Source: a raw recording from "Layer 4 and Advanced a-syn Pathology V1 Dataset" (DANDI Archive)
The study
Alpha-synuclein preformed fibrils, which seed Lewy-like aggregates, were injected into mouse primary visual cortex (V1), and neuronal calcium was imaged there in living mice: Scnn1a-Cre:GCaMP8s mice at 3-6 months and Thy1-jRGECO1a mice at a later stage. The file does not say whether this mouse got fibrils or was a control.

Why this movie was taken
It is one of many runs collected to follow layer 4 activity over months; this is a spontaneous activity run, 5 months after injection. Two-photon imaging of GCaMP8s, a calcium indicator targeted mainly to layer 4 excitatory neurons; it brightens when they fire and does not label aggregates. Left: fluorescence, fixed contrast. Right: same field, rise above each pixel's 30th percentile in the clip (dF/F, black 0%, white +129%); fine speckle is noise, embossed edges are tissue motion. The clip is a 59.6 s excerpt late in the run (raw frames 2352-2951 of 3000, 10 Hz), 150 frames, each averaging 4 raw frames (0.4 s), so fast events are blurred. Frames were rigidly aligned and smoothed; bleaching was not corrected. Scale not recorded; the picture may be rotated or mirrored. Not chosen for its content; it may be uneventful.

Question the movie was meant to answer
Which cells, if any, change in calcium signal during this spontaneous run, when, and are changes separate or shared across the field?

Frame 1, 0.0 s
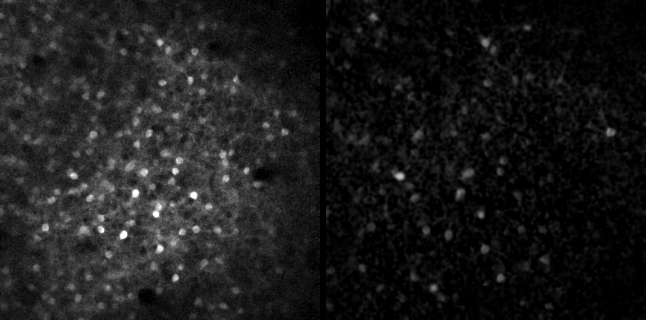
Layer 4 excitatory neurons of visual cortex are the main thalamic input stage of V1: they receive thalamic drive, excite one another and pass activity on to other layers, while inhibitory cells, mostly unlabelled here, hold their firing sparse. When one of them spikes, voltage-gated channels admit calcium, GCaMP8s binds it and brightens within tens of milliseconds, then dims as pumps and exchangers clear the calcium. The packed small round somata sit in a diffuse glow of dendrites and axons, and the large dark gaps are probably blood vessels. Steady brightness also reflects indicator expression and focus, so the brightest somata are not necessarily the most active; the rise above each cell's own baseline is the better guide.

With no imposed stimulus, the run asks whether cells fire separately or together, a balance that synuclein pathology could disturb, although this animal's treatment is unknown and aggregates are invisible here.

At this moment activity is sparse and distributed. Perhaps twenty somata are modestly above baseline, one clearly more than the rest, with another well-raised cell far from it near the edge of the labelled population, while most neurons and the neuropil between them stay near baseline. One frame cannot tell whether these elevations are rising or decaying.

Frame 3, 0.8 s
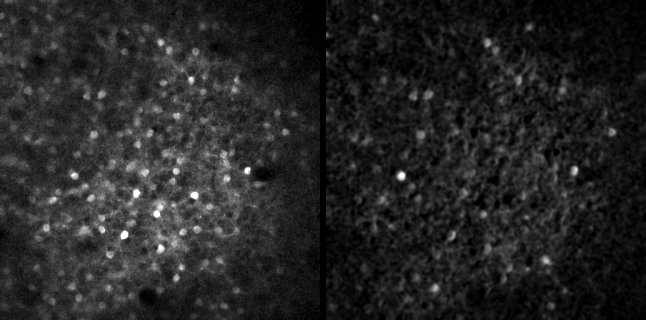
Layer 4 activity is turning over from cell to cell while a weak, widely shared rise begins around the somata. Between 0.4 and 0.8 s, a neuron beside the large vessel on the sparsely labelled flank rises from near baseline to among the strongest signals, and two adjacent somata elsewhere rise together, more modestly. The cell that already stood out eases at 0.4 s and then climbs to a new high, so it was probably spiking anew rather than simply decaying. Meanwhile the well-raised cell at the edge of the population brightens slightly and falls back to its starting level, and several lower somata gain with the background, so not every cell follows the same course.

The diffuse signal lifts abruptly at 0.8 s, by about 17% in the densely labelled region and somewhat less at its margins. Neuropil pools calcium from many dendrites and axons, so this could be shared input, perhaps linked to arousal or movement. However, embossed cell edges show the tissue shifted in the same frame, and a small focus change could produce part or all of the rise. Most somata do not join with a clear transient.

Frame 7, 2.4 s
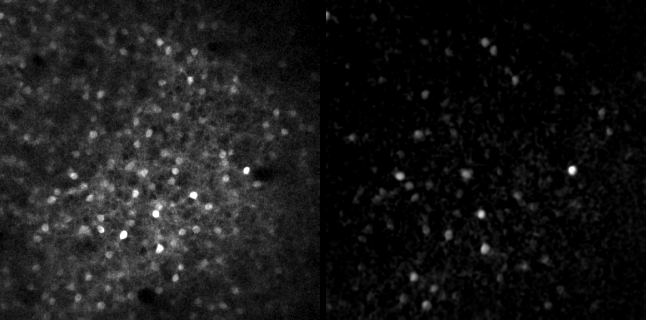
The shared diffuse rise lasts about a second and then subsides, while a handful of layer 4 neurons stay active beyond it. The neuropil remains raised through 1.6 s, weakens by 2.0 s and is near baseline at 2.4 s. Its fading begins before any obvious tissue shift, which fits calcium being cleared after a brief bout of shared input. But the tissue does shift sideways at 2.4 s, just as the remaining glow drops, so a change of focus could have contributed to both its onset and its end.

The somata follow their own timing. The neuron beside the vessel is already near its full strength by 1.2 s and edges upward through 2.4 s, when it is the strongest in the field, which suggests continued spiking. Two neurons in the dense region climb stepwise from 0.8 s and stay raised after the neuropil falls, and a central soma that had dimmed strengthens again by 1.2 s and persists. The cell that led at 0.8 s instead declines gradually, as expected if its firing slowed or stopped. Shared input may have helped recruit some of these cells, but most neurons were not visibly recruited.

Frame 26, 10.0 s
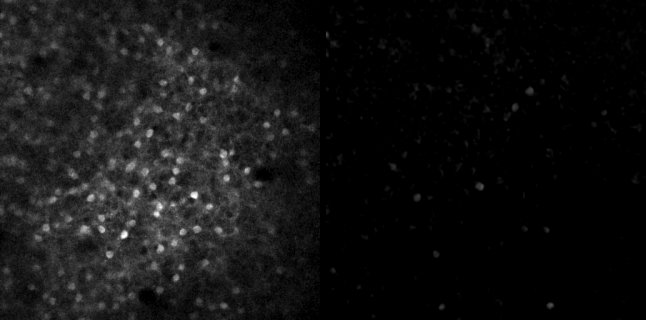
Layer 4 moves from the earlier cluster of coactive neurons to sparser, sequential firing. The neuron beside the vessel is still strongest at 3.6 s, then halves by about 4.8 s, lingers there until about 6 s and is near baseline by 8.4 s. GCaMP8s usually clears faster than this, so its spiking probably tapered off rather than stopping at once. Most of its earlier partners fade by 6.4 s.

Different cells take over: one on the sparse flank briefly at 4.8 s, one near the field's edge that jumps at 6.0 s, peaks at 6.8 s and stays raised through 8.8 s, and one in the upper dense region at 7.6 s, followed by a close neighbour that peaks at 8.4 s. At 8.8 s a lower soma lights up with thin radiating processes, probably its dendrites carrying calcium too, and it is nearly back to baseline by 10.0 s.

The neuropil rises again at 3.6 s, falls well below its usual level by 4.8 s, and returns more strongly at 6.0 s, mainly over the lower half of the field, with a weaker echo at 7.6 s. So the first shared rise was not isolated. The uneven spread argues against a uniform brightness change; these swings could reflect fluctuating common input or small focus changes. Few somata follow them.

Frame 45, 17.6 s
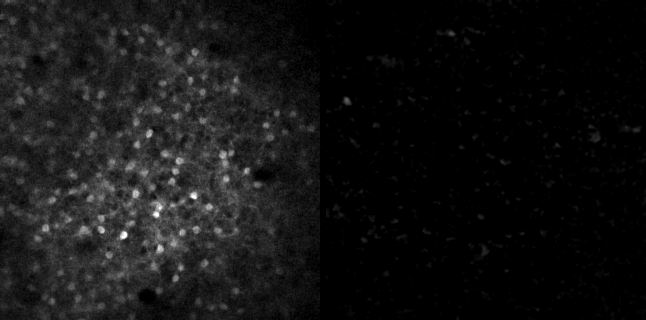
One layer 4 neuron dominates this interval with a sustained bout of firing while the rest of the population falls nearly silent. The earlier active cells have mostly faded by 11.2 s. A neuron at the edge of the field opposite the large vessel, dim at 11.2 s, starts to climb at 11.6 s and has risen sharply by 12.4 s. It is at its strongest around 12.8–13.2 s, eases until 14.8 s, strengthens again to a second, lower peak at 16.0 s, and is only slightly raised at 17.6 s. Its soma brightens in place in the raw fluorescence too, so tissue motion does not explain it. The second rise cannot be clearance, and GCaMP8s would clear a single spike well before this, so the cell probably fired repeatedly in at least two bouts.

A few distant somata rise weakly at 12.4 s, and two persist at low level to 15.2 s, but most neighbours do not join. A faint diffuse rise in the upper region accompanies the onset, while the lower dense region sits slightly below its usual level; weak rises also come at 14.4–14.8 s and 16.8 s, possibly shared input. The streaks at 15.2 s look more like movement. Such selective firing could reflect private synaptic drive or high excitability, and does not by itself indicate pathology.

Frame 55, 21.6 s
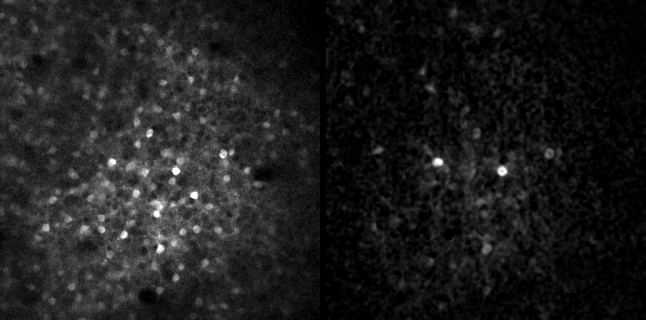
Layer 4 passes from its quietest moment so far into a renewed shared rise, capped by two neurons firing strongly together. At 18.4–18.8 s almost no soma exceeds baseline and even the speckle vanishes, so the whole field has dipped: a lull in background input is possible, but so is a slight focus or brightness change. The diffuse signal returns by 19.6 s, first over the sparser flank, then spreads through the dense region by 20.8 s. A distant soma and one near the large vessel rise weakly at 20.4 s.

Between 20.8 and 21.6 s, two separated neurons in the dense region jump from near baseline to strong signals. One is ring-shaped, as expected when GCaMP8s is excluded from the nucleus, and both brighten in raw fluorescence, so these are probably spike bursts. Surrounding neuropil and a few somata rise modestly. Common input on a rising background could have recruited the pair, but one coincidence does not show they are connected.

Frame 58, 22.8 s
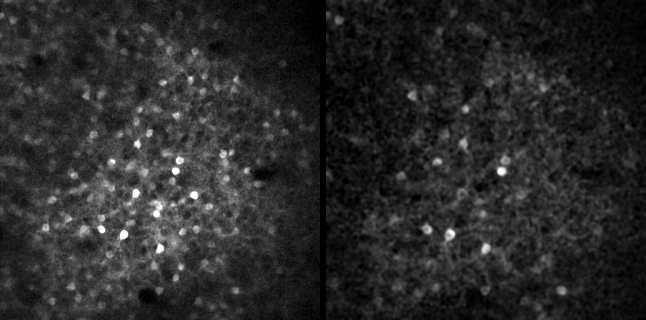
Layer 4 shifts from the two-cell burst to a broader recruitment, the most widely shared somatic activation since the early cluster. The original pair diverges: one neuron stays near its peak through 22.4 s and eases only slightly by 22.8 s, so it probably kept spiking, while its partner fades markedly, as expected when firing slows and calcium is cleared. Their coincidence was therefore brief. A lower soma climbs from 21.6 to 22.4 s, with a thin process, probably a dendrite, faintly raised beside it.

The neuropil dips at 22.0 s, begins to recover at 22.4 s and is raised across the dense region by 22.8 s. With it, roughly ten scattered neurons rise, including two neighbours in the lower dense region and a cell touching the sustained one. Several brighten as rings or discrete somata in place, without embossed edges, which favours spiking over motion. Common input probably recruited them, though focus could contribute to the diffuse part, and most labelled neurons still do not join.

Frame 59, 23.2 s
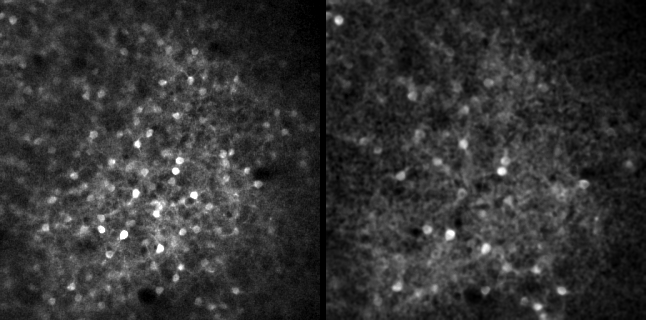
Layer 4's shared activation broadens within 0.4 s, now reaching both the dense region and its sparser margins. New signals appear or strengthen in perhaps a dozen scattered neurons, bringing the clearly raised cells to about two dozen: several in the lower dense region, one beside the large vessel, one beyond it on the sparse flank and one at the far corner of the field. The neuropil rises further with them, to about 35% above its baseline in the dense region, which fits common input reaching many dendrites and axons, with only some cells pushed to spike. Thin processes, probably dendrites, become visible beside a few active somata.

Recruitment is staggered. The sustained neuron and two strong lower cells stay bright, so they probably continue spiking, and most neurons recruited at 22.8 s hold or strengthen. Only a couple of cells ease slightly, including the partner from the earlier two-cell burst.

Somata hold their lateral positions and the tissue is not blurred, but a few rings look more filled and dark patches deepen nearby, so a slight depth shift could contribute to the diffuse rise and some fainter cells.

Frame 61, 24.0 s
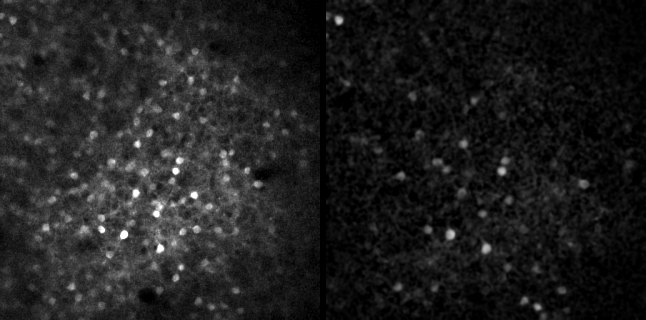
Layer 4's shared activation subsides within 0.8 s, leaving a scattered set of neurons still raised. The neuropil weakens at 23.6 s and by 24.0 s has lost roughly 70% of its rise, across both the dense region and its margins, but it remains a little above baseline. This stepwise fall fits withdrawal of common input followed by calcium clearance. A diffuse patch around one central soma vanishes with it, so a return in focus could contribute, though neither a sideways shift nor blurring accompanies the drop.

The somata outlast the neuropil. The sustained neuron, the two strong lower cells, the corner cell and the one beside the large vessel dim only partly, suggesting recent or continuing spikes. The cell touching the sustained neuron instead peaks at 23.6 s, nearly matching its neighbour, then fades, so even touching cells keep separate timing. Most other recruits weaken, while a small soma in the dense region becomes clearer at 24.0 s, partly because the surrounding glow has fallen.

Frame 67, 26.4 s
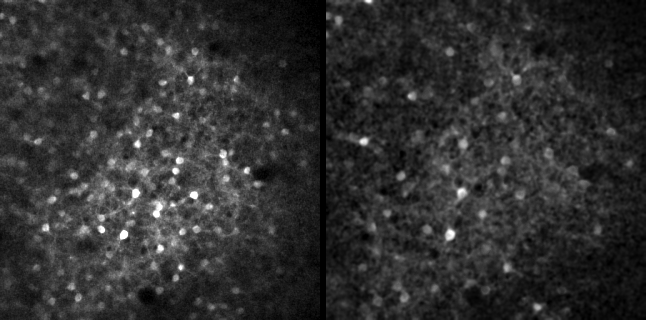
Layer 4 passes from a relay of individually timed cells into a new shared activation. As the earlier recruits decay, two touching central somata rise in turn, one at 24.4 s and its neighbour by 25.2 s, then both ease by 26.0 s; the second rebounds at 26.4 s. A soma above them has a local peak at 25.2 s, and a cell at the lower margin, already active, strengthens again then and stays bright to 26.0 s. The neuropil is only weakly raised meanwhile, so these cells fire without a strong field-wide drive.

From 25.6 s other cells climb stepwise. Neuropil follows, patchily at 26.0 s and across the dense region by 26.4 s. One of the two strong lower cells, which had been dimming, rebounds, so it probably spiked anew; the other has faded. A central soma, one on the sparse flank and one in the upper region show short processes, probably calcium-filled dendrites. The patchy start argues against a simple uniform brightness change, though focus could still contribute. Common input probably grew, but some spiking preceded it.

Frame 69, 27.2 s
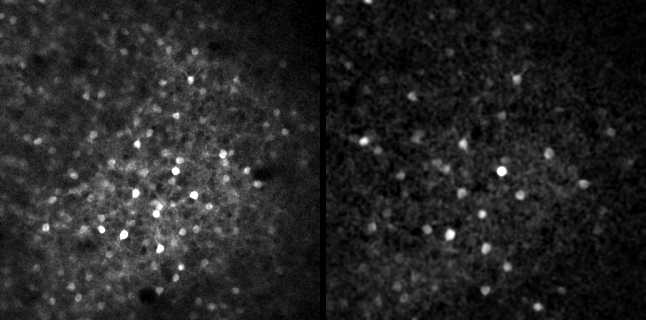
Layer 4's shared activation resolves into strong firing by selected neurons as the common signal begins to ebb. Between 26.4 and 26.8 s, a central neuron jumps from modestly raised to the strongest signal in the field and holds it at 27.2 s. It brightens in place in raw fluorescence too, so it probably fired a spike burst. The soma touching it was the more active of the two at 26.4 s, holds at 26.8 s and fades by 27.2 s, so the strong signal is not simply spilling between them.

At 26.8 s, several scattered neurons also rise, including one beside the large vessel and two in the dense region, and most persist at 27.2 s, when a lower-margin cell joins. The neuropil stays close to its peak at 26.8 s and falls by about a third by 27.2 s, but it is still clearly above baseline. Common input may have pushed these cells to threshold, with local excitation sustaining some. The rebounding lower cell stays near its peak, while a strong central neuron fades more, consistent with calcium clearance.

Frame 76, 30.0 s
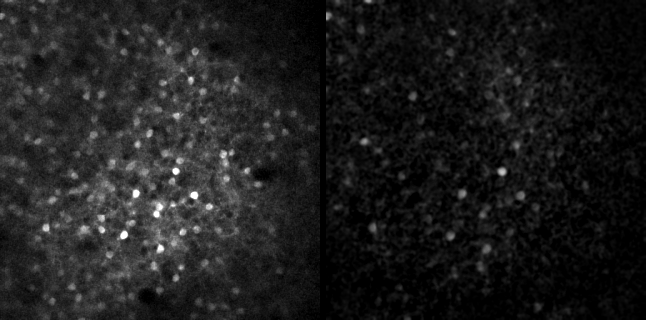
Layer 4's shared activation winds down over about three seconds, as most active neurons stop adding spikes and clear their calcium at their own pace. The neuropil drains gradually, from about 15% above baseline at 27.6 s to about 10% through 28.0–29.6 s and 7% at 30.0 s, so the common signal tapers rather than switching off. The dominant central neuron holds its peak through 28.0 s, then declines but remains among the strongest at 30.0 s. GCaMP8s clears faster than that tail, so its firing probably tapered rather than stopping at once. A cell on the flank opposite the large vessel holds until 28.8 s and then fades similarly.

Some cells depart from this decay. A small soma between the dominant neuron and the lower cells stays strong until 28.0 s, then drops sharply by 28.8 s. A neighbouring central neuron instead rebounds at 28.8 s and is still raised at 29.2 s, suggesting a few new spikes, although streaks at 28.8 s show tissue motion that may exaggerate the peak. By 30.0 s only a few other somata remain modestly raised, with a faint diffuse rise in the upper region too weak to interpret.

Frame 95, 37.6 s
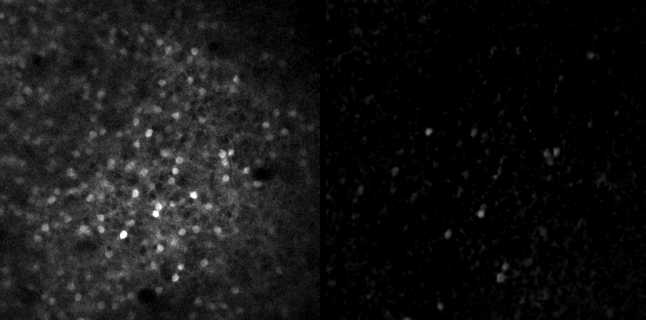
Layer 4 settles from the tail of the shared activation into sparse firing, broken by two neurons that fire strongly together and then fade. The formerly dominant central neuron dims to a weak signal by 33.6 s as calcium clears. A neuropil rise of about 14% at 30.8 s, gone by 32.0 s, and a weaker one at 33.2 s recruit few somata, and only weakly.

By 35.2 s two neurons have brightened sharply, also in raw fluorescence, so both probably fired bursts: the small soma in the lower dense region that was strong until 28.0 s, and another at the region's upper margin with short processes that are probably dendrites. The neuropil is slightly raised, so weak common input is possible. Both drop markedly by 36.4 s.

The neuropil then falls about 10% below its usual level at 36.8–37.2 s, resembling the 18.4 s lull, and begins to recover at 37.6 s. Against it, a small soma, a cluster near the large vessel and a lower-margin pair become visible. A thin, beaded process also appears at 37.6 s, but the tissue shifts slightly in that frame, so some of these modest signals may not be spiking.

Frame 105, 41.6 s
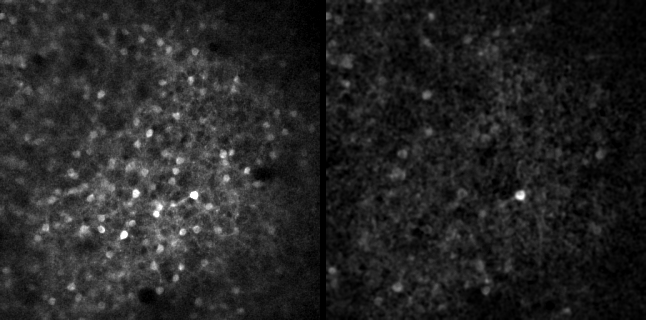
Layer 4 leaves the lull with a brief burst in a few cells near its lower margin, then a shared rise returns with one neuron firing strongly. The neuropil lifts first, at 38.0 s, as a cell at the lower edge brightens. By 38.4 s a ring-shaped soma low in the dense region jumps, also in raw fluorescence, with thin processes that are probably dendrites, and two cells on the flank opposite the large vessel are also raised. The ring-shaped soma fades sharply by 39.6 s, as expected after a short burst, while the lower-edge cell and one flank cell decay more slowly. The tissue shifts sideways between 37.6 and 38.4 s, so motion may add to the diffuse signal.

The neuropil is low again at 39.6 s, then recovers. A small central soma rises briefly at 40.8 s. Another neuron, weakly raised since 40.4 s, becomes dominant by 41.6 s, with one process filled toward the centre; this probably reflects repeated spikes. Neuropil is now about 17% above baseline across the field, and several flank cells are modestly active, suggesting common input, though deeper dark patches allow a focus contribution.

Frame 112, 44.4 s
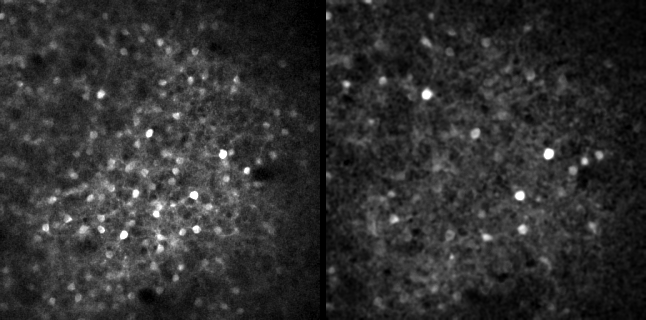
Layer 4 builds from one dominant neuron to a small set of strongly firing cells, recruited in turn rather than together, on a diffuse signal that stays raised throughout. The dominant neuron stays near its peak through 44.4 s, so it probably keeps spiking. Between 42.0 and 42.4 s a ring-shaped neuron on the large-vessel side of the dense region jumps from weakly raised to strong and then holds, while a cell on the far flank that peaked at 42.0 s fades. By 43.2 s two lower neurons join, one with a thin process that is probably a calcium-filled dendrite; it weakens slightly by 44.4 s.

The neuropil peaks about 21% above baseline at 42.0–42.4 s and eases only to about 17% at 42.8–43.6 s. The strong somata therefore fire over continuing shared signal, and local excitation or private input may select which cells respond.

At 44.0–44.4 s the neuropil climbs again across the field, to about 29%. A flank neuron modestly raised since 41.6 s, and climbing from 43.2 s, becomes strong, and a cluster around the vessel strengthens. Common input may have grown again, although a small focus contribution to the diffuse part cannot be excluded.

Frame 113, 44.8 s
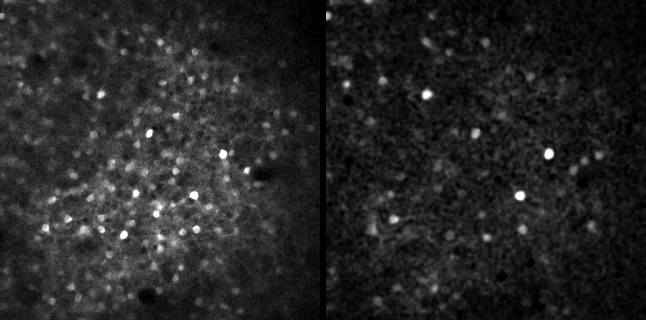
Layer 4's latest shared surge falls back within 0.4 s while the strongest neurons keep their calcium. The neuropil drops across the whole field at 44.8 s, from about 29% to 17% above baseline, so the surge was brief but the diffuse signal only returns to its level of about a second earlier. The two brightest neurons of the dense region barely change and the flank neuron that became strong at 44.4 s dims only slightly, consistent with continued or very recent spiking. The two lower neurons fade further and the cluster around the vessel weakens, as expected when firing slows and calcium is cleared.

Not every cell follows the decline: a soma at the edge of the dense region opposite the vessel holds its signal and so stands out more, with a thin process beside it that is probably a dendrite, and a lower-margin soma rises slightly.

The tissue neither shifts sideways nor blurs between these frames. Calcium clearance after a pulse of common input could explain the fall, though a small depth change cannot be excluded.

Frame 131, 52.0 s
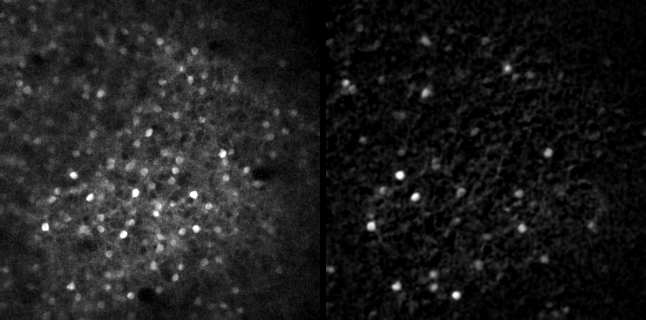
Layer 4 hands strong firing from the previous pair to a new set of neurons, one after another, across another shared rise. The neuron nearer the vessel stays strong to 50.0 s, while its partner fades from 49.2 s; by 52.0 s the first is moderately raised and the second weaker, so spiking probably tapered at different times.

A neuron opposite the vessel climbs from 46.4 s and remains strong, and a soma near it becomes strong at 47.2 s and lasts until about 50.8 s. One of the lower dense-region neurons that joined at 43.2 s rebounds abruptly at 48.8 s, its fine process probably a dendrite, while the neuropil is still building; the neuropil peaks field-wide at 49.6 s, about 26% above baseline. By 50.8 s the diffuse signal has fallen by almost half, yet two adjacent flank somata and a lower-margin cell have flared. Further neurons opposite the vessel climb stepwise and are strong at 52.0 s as the neuropil declines. Common input may have recruited some, but the latest cells probably follow more private or local drive.

An upper cell with radiating processes and a central soma tend to brighten in opposite frames, which could mean focus shifts rather than alternating spikes; embossed edges at 52.0 s also show tissue motion.

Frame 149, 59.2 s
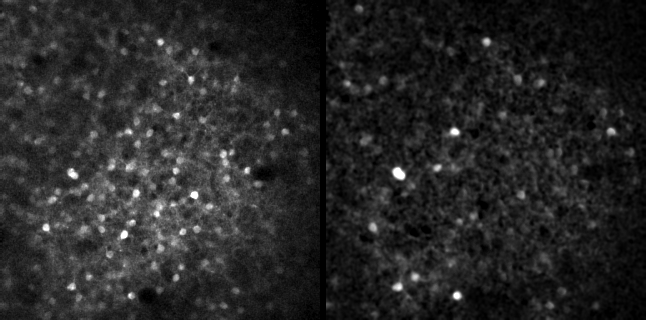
Layer 4 drops back from its scattered burst, then builds a new, gradual shared rise that ends the interval with several neurons firing strongly. By 53.2 s most of the neurons strong at 52.0 s have dimmed against low neuropil, as expected when spiking slows and calcium is cleared. The brightest decay more slowly: the neuron opposite the vessel is still clearly raised at 54.4 s and lowest near 55.6 s, while a lower-margin cell never falls to baseline and peaks again at 56.0 s. Neuropil recovers slowly from 54.4 s, patchily in the lower dense region at 55.6 s, and is about 19% above baseline field-wide by 59.2 s, perhaps from growing common input, though focus may contribute.

On the flank opposite the large vessel, the same neuron reactivates from 56.0 s and is at full strength by 57.6 s. By 58.8 s its signal is two-lobed, also in raw fluorescence, so a touching neighbour has probably joined. A nearby soma rises from 56.4 s, peaks at 58.0 s and stays strong. An upper-margin and a far-flank cell strengthen by 58.4 s, a central cell and one beyond the vessel jump by 58.8 s, and the lower-margin cell rebounds, suggesting new spikes.

Over the minute, firing passed among individually timed neurons, over shared swings that recruited only some of them.

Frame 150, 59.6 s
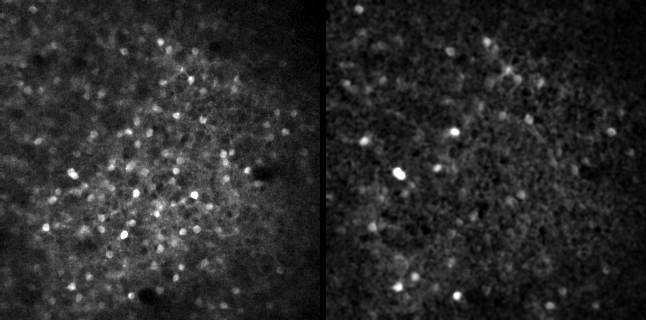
Layer 4's shared activation recruits a few more neurons in the clip's last 0.4 s, while the strongest cells hold. The two-lobed pair, the central neuron and the upper-margin cell barely change, consistent with continued or very recent spiking, whereas the neuron beyond the vessel dims as calcium begins to clear. On the flank opposite the vessel, a soma jumps from weakly raised to strong and brightens in raw fluorescence too, so it probably fired a burst.

In the upper region, a small star-shaped cell appears with several radiating processes, probably calcium-filled dendrites, and a ring-shaped soma and another cell rise modestly. The same upper cell gave a radiating signal around 52.0 s that may have depended on focus. Dark patches elsewhere change shape as the star appears, so a depth shift remains plausible here. Neuropil rises slightly further, so common input may still be growing as the clip ends, still reaching threshold in only a minority of cells.

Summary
Layer 4 excitatory neurons receive thalamic input and excite one another, while inhibition normally keeps firing sparse; GCaMP8s reports the calcium that follows spikes. Activity here stayed sparse and passed between changing sets of neurons. A few cells outlasted a brief diffuse rise at 0.8–2.0 s, and then one neuron dominated from 12.4 to 16.4 s, with peaks near 13 and 16 s. After a lull near 18.4–18.8 s, two separated neurons burst together at 21.6 s, and about two dozen scattered cells were raised by 23.2 s. Shared activation largely subsided by 24.0 s and returned at 26.4 s, with a strong central neuron from 26.8 s, before draining away over several seconds. Another lull around 37 s gave way to staggered recruitment at 41.6–44.4 s over a continuously raised diffuse signal, a further shared rise at 49.6 s, more individually timed bursts around 52.0 s, and a gradual rise to 59.6 s. Fluctuating common input, with private drive or local excitation selecting cells, would explain this pattern, but none of these inputs was measured.

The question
The movie answers this partly. Individual neurons clearly change: the pair at 21.6 s, the strong cells at 44.4 s and the late-active neurons at 59.6 s stand out on both sides of the display. Their timing is individual but not independent of the field. Most labelled cells never join a given event, and the typical pair of active cells is almost uncorrelated (median 0.03), yet the number of raised cells follows the diffuse signal (correlation 0.80). Diffuse rises of roughly 20–35% occur, notably at 23.2, 26.4, 44.4, 49.6 and 59.6 s, with a smaller one at 0.8 s. In other imaging of V1, layer 2/3 neuropil fluctuations that are independent of the stimulus are also highly coherent across the cortical surface [PMC5519560]. Several rises here are uneven across the field, so a uniform brightness change is not a sufficient explanation. Sideways motion accompanies the 0.8 s rise. The large rises at 23.2, 26.4 and 44.4 s come without obvious sideways shift or blur, but small depth changes cannot be excluded, so the exact neural share is uncertain. Averaging to 0.4 s hides spike order. Without treatment status, a control or aggregate labelling, nothing here can be attributed to synuclein pathology.

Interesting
1. Shared diffuse rises accompany different subsets of somata at 23.2, 26.4, 44.4 and 49.6 s. Excitability or recent input may select which cells respond. Confidence is moderate. Repeated runs with pupil and running measurements, plus a calcium-independent structural marker to track focus, would test this.

2. Some neurons stay strongly raised for seconds as the neuropil rises and falls, including the dominant cell that persisted from 41.6 s to about 50 s and its vessel-side partner from 42.4 to 50.0 s. Repeated spiking probably sustains them, perhaps through recurrent excitation. Confidence is moderate for the bouts, low for their cause. Faster imaging with targeted electrical recording, then local silencing of layer 4 partners, would separate spiking from slow calcium clearance and test recurrence.

3. Some neurons are active repeatedly. The leading neuron at 0.0–0.8 s is modestly active again around 23–28 s and climbs from 46.4 s, staying raised to the end, joined at 58.8 s by a probable touching neighbour. A small soma in the lower dense region is strong near 2 s, at 26.8–28.0 s and at 35.2 s. A recurrently active or unusually excitable subset may exist. Confidence is low from one minute. Tracking cells across sessions against shuffled event times, in fibril-injected and control mice, would test it.

